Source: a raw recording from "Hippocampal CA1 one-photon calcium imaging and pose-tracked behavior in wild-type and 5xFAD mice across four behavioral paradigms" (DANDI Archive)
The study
The collection (201 sessions, 47 mice) was made for asking how CA1 cells represent place, movement, objects and context across days, genotypes and treatments (saline or the NMDA-receptor blocker MK-801).

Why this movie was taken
It is one routine recording of many, not chosen for what it shows. Wild-type female F31, 12 months old, freely explores a round 98 cm open field on day 1 of 3; she is in the MK-801 group but had no injection yet. Dorsal CA1 is seen through a GRIN lens with a head-mounted miniscope; GCaMP6s brightens as calcium rises in active neurons. Left: fluorescence, fixed contrast. Right: local dF/F above each pixel's 30th percentile, diffuse background removed (black 0, white +26.5%), so field-wide changes show only on the left. The clip covers 59.43 s from 364 s into the session; 178 frames, each averaging 10 (about 0.34 s), so fast events are blurred. Pixels 2.15 µm. Compression leaves blocky texture; motion was corrected by the authors, bleaching was not. Scored behaviour: faster movement mainly at 0-12 and 48-58 s, about 1-3 cm/s between; middle zone 0.8-7.8 s, otherwise by the wall; rearing at 3.8-5.4, 15.2-15.9, 42.9-44.1, 49.8-51.1, 53.2-53.8 and 56.4-59.2 s.

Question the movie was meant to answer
Which CA1 cells change in calcium, where and when, and does this relate to the mouse's position, speed or rearing?

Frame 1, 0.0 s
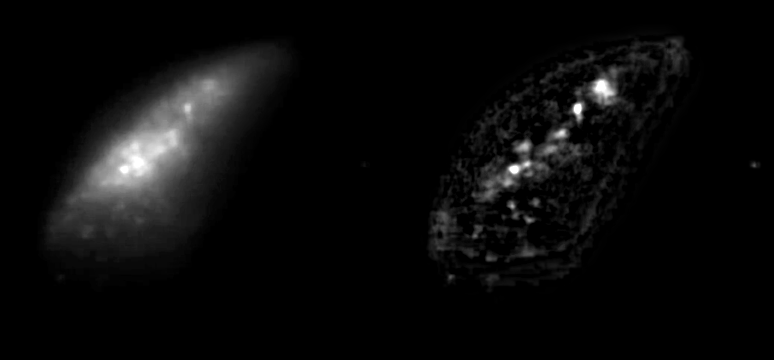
Dorsal CA1 pyramidal cells lie packed in a thin sheet, and each integrates input from CA3 and entorhinal cortex, modulated by local interneurons. When one fires a burst, voltage-gated channels and NMDA receptors let calcium in, and GCaMP6s brightens within a few hundred milliseconds, then fades over a second or more, so each flash is a smeared record of recent spiking. In other recordings many of these cells are place cells, each firing in one part of an arena and mostly silent elsewhere, with running speed also shaping activity. This clip, taken before any MK-801, asks whether that sparse code can be seen as this mouse moves, pauses and rears.

At the start the mouse is moving fast, not yet in the middle zone, and only a small subset of cells has raised calcium. Three foci stand out along the brightest, elongated band of labelled tissue: two compact, soma-sized ones and a broader one with a halo, probably several neighbours or out-of-focus neuropil. Weaker cells lie between them, with a faint cluster beside the band. The diffuse raw glow is mostly resting indicator and scattered light, so it does not show that the whole band is active. Since these cells are already bright, their onsets preceded the clip, and one frame cannot link them to place or speed.

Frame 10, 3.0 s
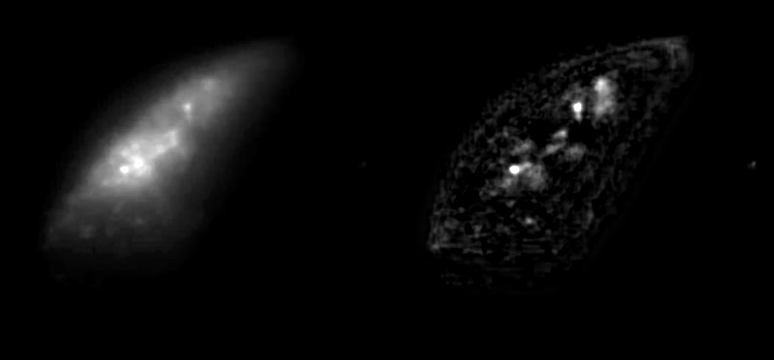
The active set of CA1 cells is turning over gradually while two members stay on. The two compact somata remain at display white throughout these 3 s, but the unclipped raw fluorescence shows that they differ beneath that ceiling: the upper one loses about a tenth of its contrast against its surround, while the lower dips and then climbs by about a quarter from 2.3 s. Calcium from a single burst should fade noticeably on GCaMP6s in that time, so they probably keep firing, each on its own time course.

Other sources trade places. The broad focus at the far end of the band loses its intense core, while tissue just beside it brightens from about 2 s. This supports the earlier guess that it contains several sources. Over the same second, a soft-edged patch grows next to the lower bright soma, probably from out-of-focus cells or neuropil. The weaker cells along the band and most of the small cluster beside it fade, as expected once firing stops.

The mouse averages about 8 cm/s for the first 2 s, entering the middle zone at 0.8 s, then slows to about 3 cm/s, all before any rearing. The slow handover fits a changing place code, but one crossing cannot separate position from speed or chance.

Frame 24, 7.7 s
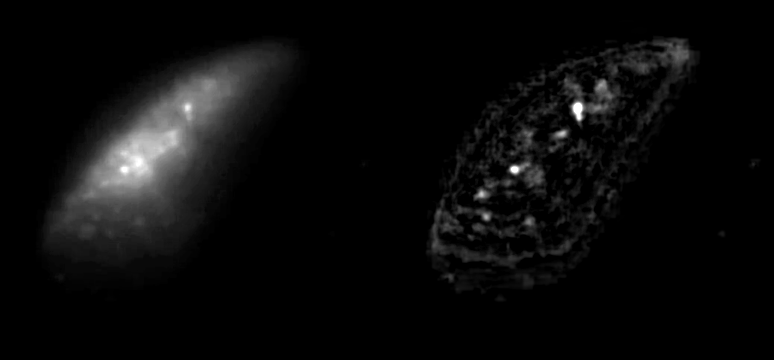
The upper of the two persistent cells is gaining calcium while activity around it subsides. From about 5.0-5.4 s its raw contrast climbs by roughly a third to a peak near 7.7 s, its saturated core widens and a short tail strengthens. It is probably firing repeatedly, so that calcium builds up faster than it is cleared; the tail could be a proximal dendrite or an overlapping neighbour. The lower soma peaks near 5.4 s and slips slightly by 7.7 s, so the two do not simply rise and fall together.

The broad patch beside the upper cell changes unevenly: its part nearest the soma sharpens around 3.7-4.7 s, then the whole patch fades, again suggesting several sources. Near the lower end of the band, two compact cells switch on together at about 7 s, within a few frames, in the fastest stretch of running so far (about 20 cm/s at 6-8 s). The tissue stays registered to within about 1 µm, so these are calcium rises and not sideways image movement.

Rearing (3.8-5.4 s) brings no broad recruitment; the field-wide fluorescence dips during it and recovers as the mouse accelerates. The upper cell's rise starts as the rear ends, and the two new cells appear during the sprint toward the middle-zone exit; neither is yet a demonstrated tuning.

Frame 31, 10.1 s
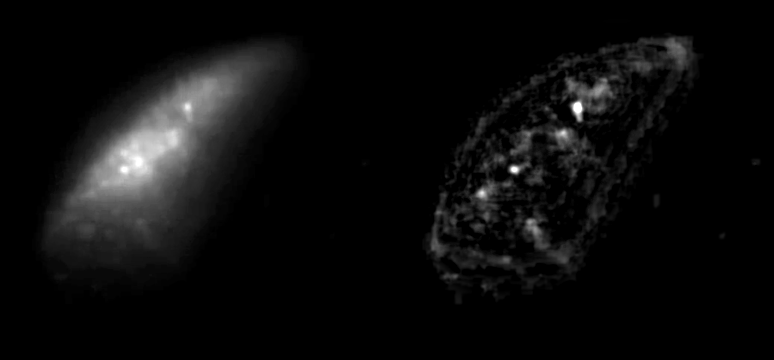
Different CA1 cells are now following separate calcium time courses as the mouse runs along the wall, having left the middle zone at 7.8 s. The two cells that appeared near the band's lower end diverge: one keeps brightening to about 9.4 s and then softens, while its neighbour holds until about 9.1 s and drops to about half by 10.1 s. This fits a short burst in one cell and longer firing in the other.

Beside the band, a weak focus dims until about 9.4 s, then an elongated patch brightens there within about 0.7 s, probably overlapping cells or a cell with its dendrite. The soft patch by the lower persistent soma decays, while that soma stays bright, so the two signals are at least partly independent.

Meanwhile the whole field of raw fluorescence brightens, by about 7% in the bright band between 7.7 and 10.1 s, following the sprint by a couple of seconds. This diffuse light probably sums neuropil and out-of-focus cells, so the population as a whole may be more active than the few sharp sources suggest, although a change of focus or blood volume could also contribute.

The upper cell still sits at display white, but its raw contrast has begun to fall. Its activity spans the zone exit, so it does not follow the middle-zone boundary.

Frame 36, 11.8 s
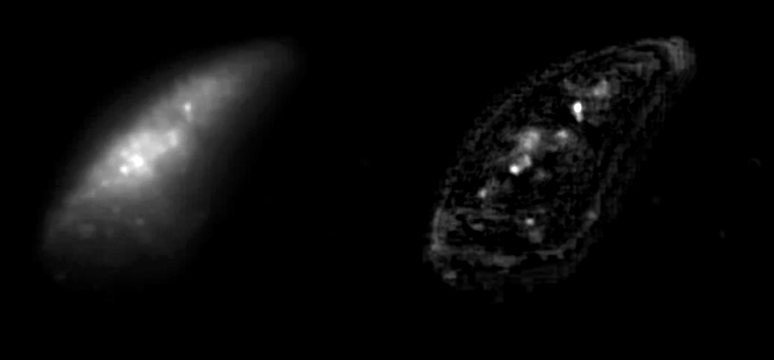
A group of CA1 cells in the middle of the band is becoming active as the mouse runs along the wall. From about 10.4 s calcium rises in a soft patch between the two persistent somata, and from about 10.7 s a second source grows right against the lower soma. Both are still bright at 11.8 s, and local raw contrast rises in the patch too, although the field-wide fluorescence is already declining from its 10.1 s maximum, so this recruitment is specific to these cells. The build-up over about a second fits repeated firing summing on slow GCaMP6s. The patch's blurred edge suggests several overlapping or out-of-focus cells, possibly with neuropil. The source beside the soma could be a neighbouring cell, or the soft patch seen there earlier becoming active again.

Elsewhere, the focus near the band's lower end keeps fading. In the elongated patch beside the band, one end sharpens into a compact focus while the rest dims, which favours separate overlapping sources over one cell with its dendrite. The upper cell stays at display white only because of clipping; its raw contrast keeps sliding while the mouse still runs.

With no rearing or zone crossing here, neither triggered the rise; wall position and running remain confounded.

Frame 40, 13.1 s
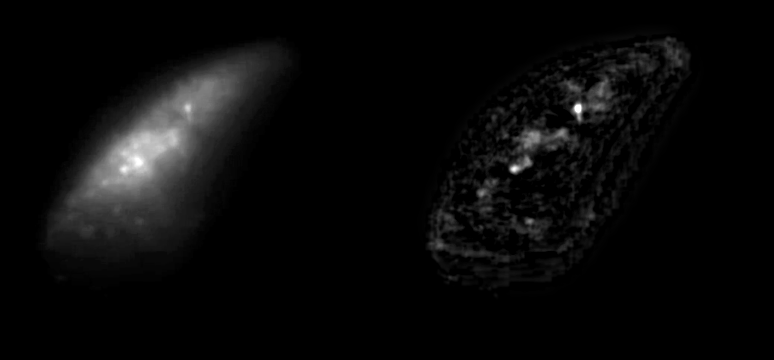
The population is quietening just as the mouse slows at about 12 s. Raw fluorescence falls across the whole field, by about 6% within one 0.34 s step at 12.8 s, so the dimming is not confined to the mid-band. Neuropil and out-of-focus cells losing shared drive would do this, although so sudden a step could also include a change in focus or light collection.

On top of that, the mid-band group divides. The outer part of the patch recruited during the run loses calcium over more than a second, as expected from reduced firing, slow clearance and GCaMP6s decay, while its compact core holds nearly steady. The source against the lower soma fades only a little, and the compact focus beside the band loses most of its signal.

The two persistent somata remain among the brightest cells, but their raw contrast is running down gradually. The upper has been falling since about 8 s and the lower since about 5-6 s, so neither decline was set off by slowing. Weak signal spreads beside the upper cell and bridges the mid-band sources from 12.8 s, when the diffuse background subtracted from the signal drops, so it is uncertain.

Slowing may have withdrawn drive from some cells, as running speed modulates CA1 in other work (event rates rise from rest to running in PMC10641898), but leaving a place field would look the same.

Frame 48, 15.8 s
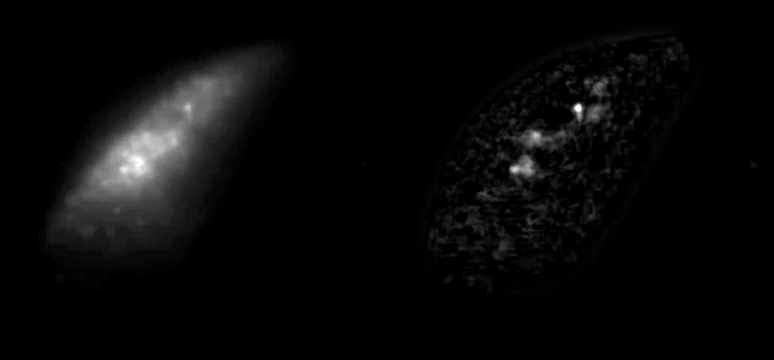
CA1 cells in the mid-band are becoming active again while the mouse is nearly still by the wall. The patch between the two persistent somata fades at its edges until about 14.1 s. Its compact core then steps up between 14.1 and 15.1 s, gaining about a third in raw contrast, while the end nearer the upper cell dims. This fits renewed firing in one cell among fading neighbours, and it supports the patch holding several sources.

The source against the lower soma broadens from about 14.1 s and stays bright, as that soma gradually loses its saturated core. Their opposite trends favour a separate neighbour over one spreading cell. The upper cell remains very bright, its core slightly smaller at the end as its raw contrast goes on falling, while the weak foci at the lower band and beside it fade out. Diffuse raw fluorescence also keeps sinking across the field, in step with the low speed.

Renewed activity at low speed, against a falling background, weakens slowing alone as the cause of the earlier decline. The core's rise precedes the rear at 15.2 s, which brings no obvious broad recruitment so far.

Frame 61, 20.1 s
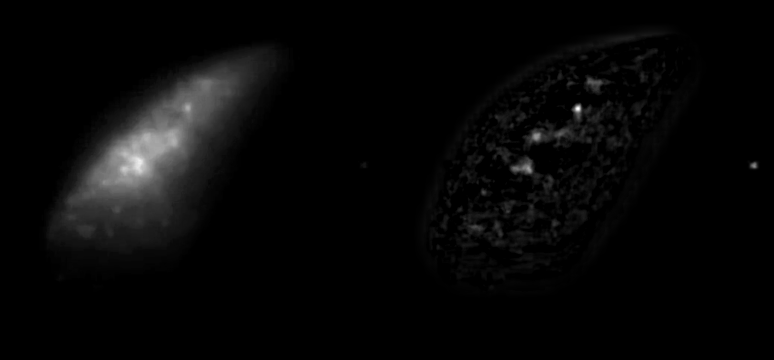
Calcium is slowly running down in the active CA1 cells while the mouse stays nearly still by the wall, and no strong new group replaces them. The upper cell's saturated core shrinks and its tail weakens visibly from about 18 s, but this is only where it drops below the display ceiling: its raw contrast has fallen smoothly since about 8 s and has now lost about 40%. The lower soma, long one of the brightest, has lost about half, and its neighbour loses its broad upper part but keeps a compact lower portion. The mid-band core holds to about 19.5 s before weakening.

A single burst should fade faster on GCaMP6s than this drift over more than 10 s, so firing probably thins out rather than stopping, or the cell clears a large calcium load slowly. The CAG promoter is not restricted to pyramidal cells, so a tonically active interneuron is also possible. Diffuse fluorescence falls a further 10% across the field in this interval, so a slow focus change or bleaching could contribute to the shared decline.

The rear ended at 15.9 s without delayed recruitment. With speed low throughout, the further fall does not need a further change in speed, although it may be a slow after-effect of the earlier slowing.

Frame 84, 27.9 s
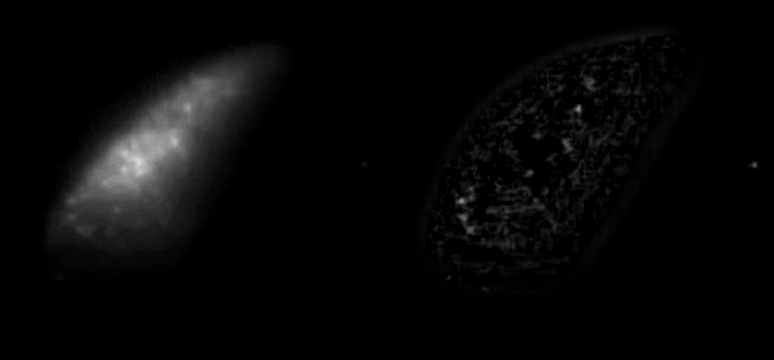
CA1 activity is passing from the long-active cells to a sparse series of others while the mouse stays slow by the wall, without rearing. By 21.2 s calcium has risen in two compact sources, one within the lower soma's cluster and one just beyond it. The second rises within about 0.7 s and largely fades by about 24 s, as expected after a short burst, while the first stays visible longer. Two neighbouring foci at the band's lower margin follow by 24.2 s and last to at least 26.5 s. An elongated source below the upper cell then brightens from 25.5 s, peaks near 26.2 s, also in the raw fluorescence, and is already weak at 27.9 s.

Meanwhile the mid-band core nearly disappears and the upper cell keeps declining. New sharp transients elsewhere make focus loss or bleaching unlikely as the whole explanation.

Low speed therefore does not silence this population, although the diffuse fluorescence stays at a low level. Local position or head direction could drive these cells, since in rats CA1 keeps representing place during immobility, and so could ripple-related reactivation (PMC5576488); 0.34 s averaging cannot distinguish them. The lower-margin foci do not move sideways by more than about 1 µm, so they are not registration errors, but they brighten gradually over several seconds and a small focus change remains possible there.

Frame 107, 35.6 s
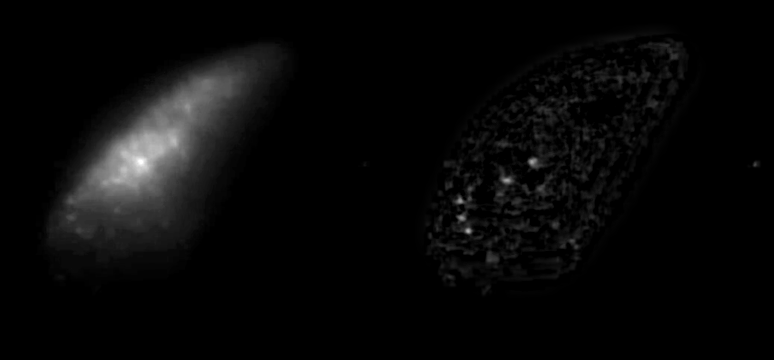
Activity passes between neighbouring CA1 cells in the lower-middle band while the mouse stays slow by the wall, again without rearing. Calcium first rises in a soft patch by 29.2 s, which gains a compact core by 31.6 s and has largely decayed by 34.2 s. As it declines, a soma-sized source near it appears by 32.6-32.9 s, peaks near 34.2 s and stays bright at 35.6 s. Its raw contrast doubles too, so real calcium entry is the likely cause.

Two cells come back. The compact source that burst at 21.2 s lights up again at the same site from 31.9 s and fades by about 35 s. By 35.3 s another compact source appears farther down the band, where a weaker cell was active at the start of the clip. A broader patch near the lower edge comes and goes between about 30 and 34 s.

The upper cell's long decline sinks into the display background, probably as its firing thins to little, though a faint raw spot remains. A chain of small foci at the band's lower end persists with uneven brightness; sideways image shift is too small to produce this, so sustained firing or a slow focus change are the alternatives.

This sequence at steady low speed argues against speed or rearing as its trigger; small changes in position or heading, or internally generated activity, remain possible.

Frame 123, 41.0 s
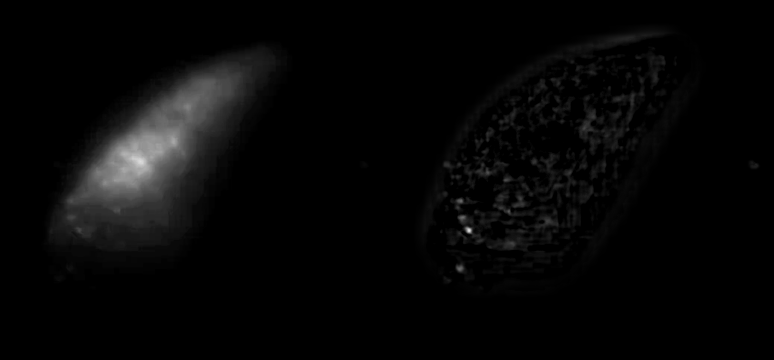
The mid-band CA1 cells that had just taken over are falling silent while the mouse stays slow by the wall, so the active set shrinks to a few sources at the band's lower end. The cell that peaked near 34.2 s loses calcium over about 3-4 s and is weak by 39.3 s, and its bright raw spot fades too. The compact source farther down the band outlasts it, staying visible to 40.0 s before nearly vanishing by 41.0 s. These tails are long for a single burst, so slow GCaMP6s decay is probably prolonged by a few late spikes. Next to them, the small source that lit up at 21 and 32 s brightens a third time, from 37.6 s to a peak at 38.6 s, again with a raw signal. One cell thus fires repeatedly while the mouse barely moves.

In the lower chain, the upper two foci weaken while the lowest brightens, and another focus beyond it appears by 39.3 s and strengthens by 41.0 s. Their opposite trends suggest separate cells; sideways shift is ruled out at this scale, but a focus change remains possible.

With no rearing and little movement, neither behaviour readily explains this turnover, and diffuse fluorescence reaches its lowest level so far at 41.0 s.

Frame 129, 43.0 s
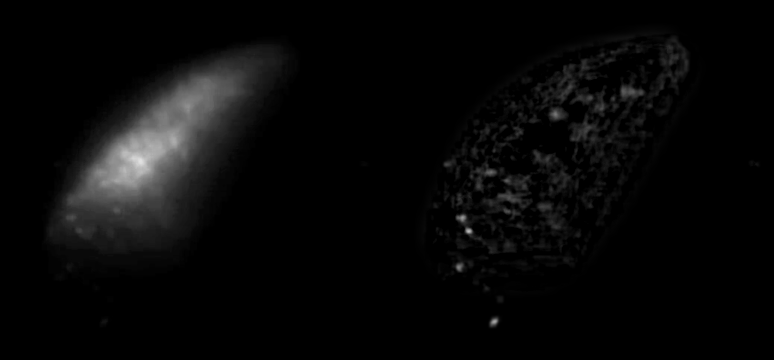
CA1 is brightening as a whole after the lull, just before the mouse rears at 42.9 s. Raw fluorescence across the field climbs by about 11% in the bright band between 41.0 and 43.0 s, starting more than a second before the rear while the speed averages only 2 cm/s. Shared input to neuropil and many out-of-focus cells could produce this; a change in posture that alters focus or light collection is the main alternative.

Among resolved sources, only weak and scattered ones join. An elongated patch toward the band's far end appears by 41.6 s. A rounded, soma-sized source then rises nearer the middle between 42.0 and 42.3 s and persists, becoming more compact at 43.0 s, with a small rise in local raw contrast. Their staggered onsets fit modest firing in separate cells, with blurred edges suggesting out-of-focus somata or neuropil.

In the lower chain, the lowest bright focus weakens slightly as the one above it strengthens, reversing the earlier trend. The tissue does not shift sideways enough to exchange signal between them, so separate sources remain the simpler reading.

Because recruitment begins before the rear, the rear did not start it, though preparatory movement or rising arousal remains possible.

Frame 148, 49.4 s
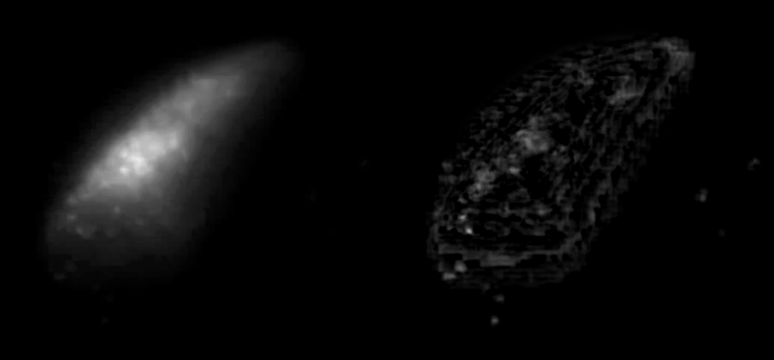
CA1 activity stays sparse through the rear, then rises as the mouse speeds up around 48 s. The field-wide rise seen before the rear peaks at 43.7 s, during it, and drains away by 46.3 s. A second, larger one begins at about 47 s and reaches about 17% in the bright band by 49.4 s. It starts within about a second of the faster movement, whose timing is known only in 2 s steps.

The rounded upper source outlasts most of the rear but is gone by 45.3 s, as expected once brief firing stops. A soft patch lower in the band brightens by 44.0 s, around the rear's end, and fades by 46.3 s. It returns weakly at 47.3 s and strengthens by 49.4 s, when a broader patch appears farther up the band, probably neuropil and overlapping or out-of-focus cells. Beside it, a compact focus emerges from 48.7-49.0 s. It sits within about 2 µm of the lower soma that was bright during the first run and faded during stillness, so that cell is probably firing again.

Running may provide drive, but a changed place or heading would fit too.

The lower chain dims at 46.3 s and recovers afterwards, together with the field-wide light and with a fixed spot outside the tissue, so that change need not reflect firing.

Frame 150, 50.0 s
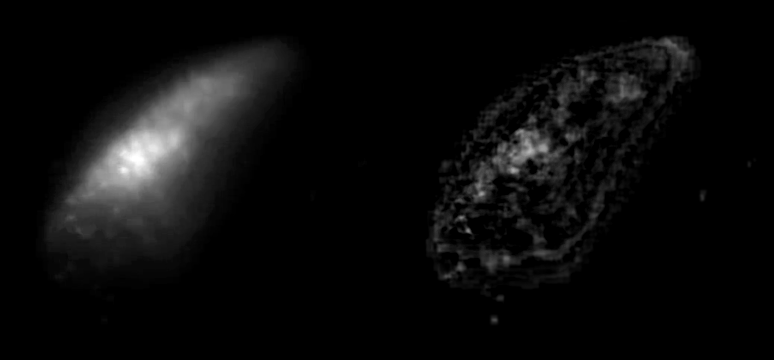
CA1 fluorescence is surging across the whole field as the mouse moves faster and begins to rear at 49.8 s. In the bright band it is about 12% higher than at 49.4 s and about 30% higher than at 46.3 s. The fractional rise is nearly the same over most of the tissue and only modestly larger in the mid-band, so much of the broad mid-band patch is probably the brightest part of a shared rise. Neuropil carrying CA3 or entorhinal input and many out-of-focus cells would spread light this way; brain movement or a focus change with running could add to it.

On top of this, local activity grows. The patch already active at 49.4 s brightens by 49.7 s, signal extends down the band past the compact focus, which gains strongly in raw contrast, and a small core sharpens in the lower patch by 50.0 s. A separate patch toward the far end also strengthens.

The rise started before the rear, so rearing did not initiate it, although it may have added to it; running, preparation to rear and a new location remain confounded. The tissue itself stays in register within about 1 µm, so sideways shift did not create the spread.

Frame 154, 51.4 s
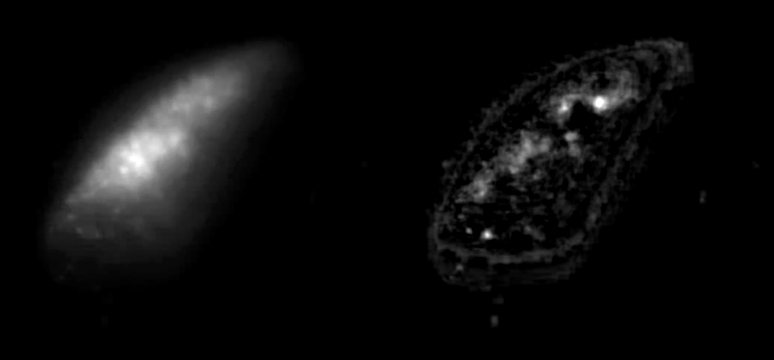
Individual CA1 cells farther up the band are now firing strongly, on top of the field-wide rise, which has levelled off. A small source beside the mid-band becomes clear by 50.4 s. A compact soma-sized source farther up emerges by 50.7 s and then holds, while its neighbour is faint at that point, strong by 51.0 s and at the display's white level at 51.4 s. This stepwise growth over about 0.7 s, with different timing next door, fits a burst or closely spaced spikes loading one cell with calcium faster than it can be cleared. The dark gap between them covers the site of the long-active upper cell from early in the clip, whose signal now lies below its own baseline, and background subtraction probably widens the gap; it does not show inhibition.

The mid-band patch stops spreading and softens slightly, so shared drive there may be easing. Near the lower end of the band, beside the chain, a new compact cell lights up from 50.7 s and is near its peak by 51.4 s, with a clear rise in local raw contrast, so it is a genuine transient.

Both upper cells light up during the rear, and the brighter one keeps rising after it ends at 51.1 s. Rear-related firing is possible, but earlier rears lacked such clear recruitment, and faster movement or location could explain it.

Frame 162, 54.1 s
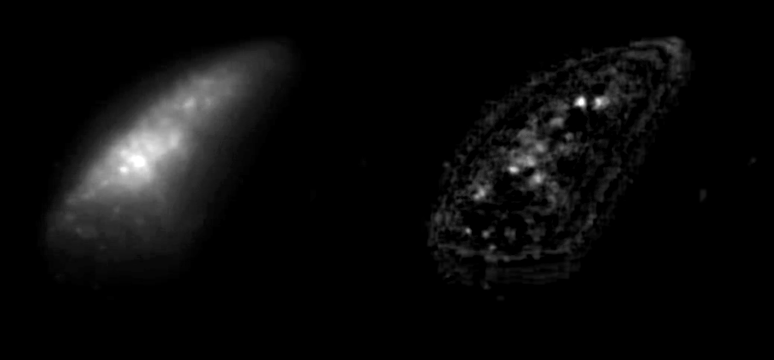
The shared mid-band rise is breaking up into separate active CA1 cells while the mouse runs by the wall. At its lower margin the returning lower soma, never fully silent since about 49 s, stands out again by 52.4 s, and a rounder source beside it emerges by 52.7 s and strengthens. The surrounding haze thins, so diffuse neuropil or out-of-focus input is probably easing here as these cells keep firing, although the field-wide raw level stays high. Another focus and a brighter raw core appear next to them at 54.1 s.

Farther up, the cell that had just fired strongly stays bright until about 52.4 s, then slowly loses calcium as its firing subsides. A new soma-sized source close beside it begins to rise at 52.7 s, is bright at 53.1 s and nears display white by 53.4 s. The older cell keeps its place, so image shift cannot explain this handover. The newcomer lies at the edge of the dark gap, about 15 µm from the centre of the early upper cell, so it is probably a different cell.

Its onset slightly precedes the rear at 53.2-53.8 s, so the rear is unlikely to have started it. The older cell declines through that rear, so the two share no simple rearing response. The compact cell beside the lower chain decays over about 2-3 s, as expected after a burst.

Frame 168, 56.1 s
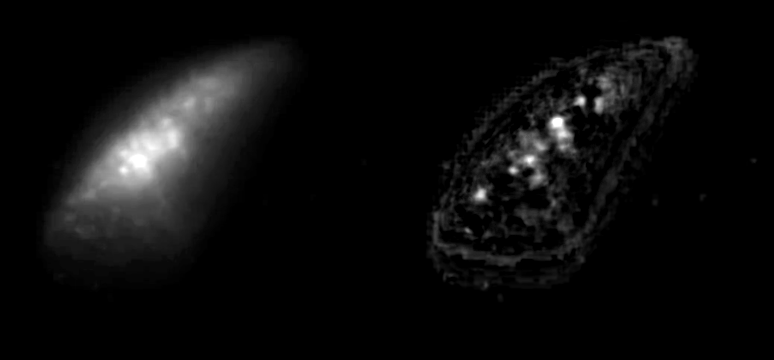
Another CA1 cell fires strongly between the upper pair and the mid-band cluster while the mouse keeps running by the wall. Its calcium is faint at 54.1 s, clear by 54.4 s and near display white by 54.7 s, then stays there. A rise within about 0.6 s fits a burst, and the plateau suggests continued firing, although white-level clipping could hide a partial decline. From about 55.4 s a patch directly below it brightens too, as does the raw fluorescence there by 56.1 s. A weaker source occupied the same place, within about 2 µm, during the first run, so a cell from that group may be returning; a later-recruited neighbour or a dendrite is possible.

Elsewhere, a compact cell lower in the band and the mid-band core sharpen by about 54.7 s and persist. The lower one lies where a cell lit up during the sprint at 7 s. The upper pair slowly loses calcium, while field-wide fluorescence climbs again.

The strong onset falls after the rear ending at 53.8 s and before the next at 56.4 s, so rearing is not needed during firing. Running and wall location remain confounded. The lower chain fades; sideways shift is too small to explain that, but firing and focus cannot be told apart there.

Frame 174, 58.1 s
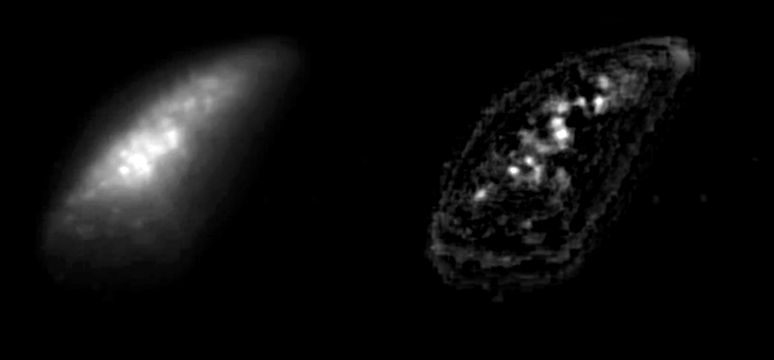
Activity is passing to a neighbouring CA1 cell as the mouse runs by the wall and rears from 56.4 s. The patch below the strongly firing cell condenses into a soma-sized source at display white by 56.4 s and stays bright. This favours a second soma over the dendrite I allowed earlier, and its position matches the weaker source active there during the first run. The first cell holds until about 57.4 s, then its core shrinks by 58.1 s, probably as its firing thins and calcium clears. Because they touch but differ in timing, they are probably separate cells.

A soft, elongated patch beside the mid-band cluster strengthens from 56.4 s and weakens by 58.1 s, consistent with out-of-focus cells or neuropil. Another source grows between the bright pair and the upper cells from 57.8 s. One upper cell and the returning lower soma also sharpen at 58.1 s; the upper one gains raw contrast with no matching tissue shift, so it is probably firing again.

Diffuse fluorescence reaches its highest level so far, about 6% above that at 56.1 s in the bright band, after several seconds at about 10 cm/s. The second cell began rising before this rear, so rearing did not start its activity, though it may have boosted it. Speed and location remain confounded.

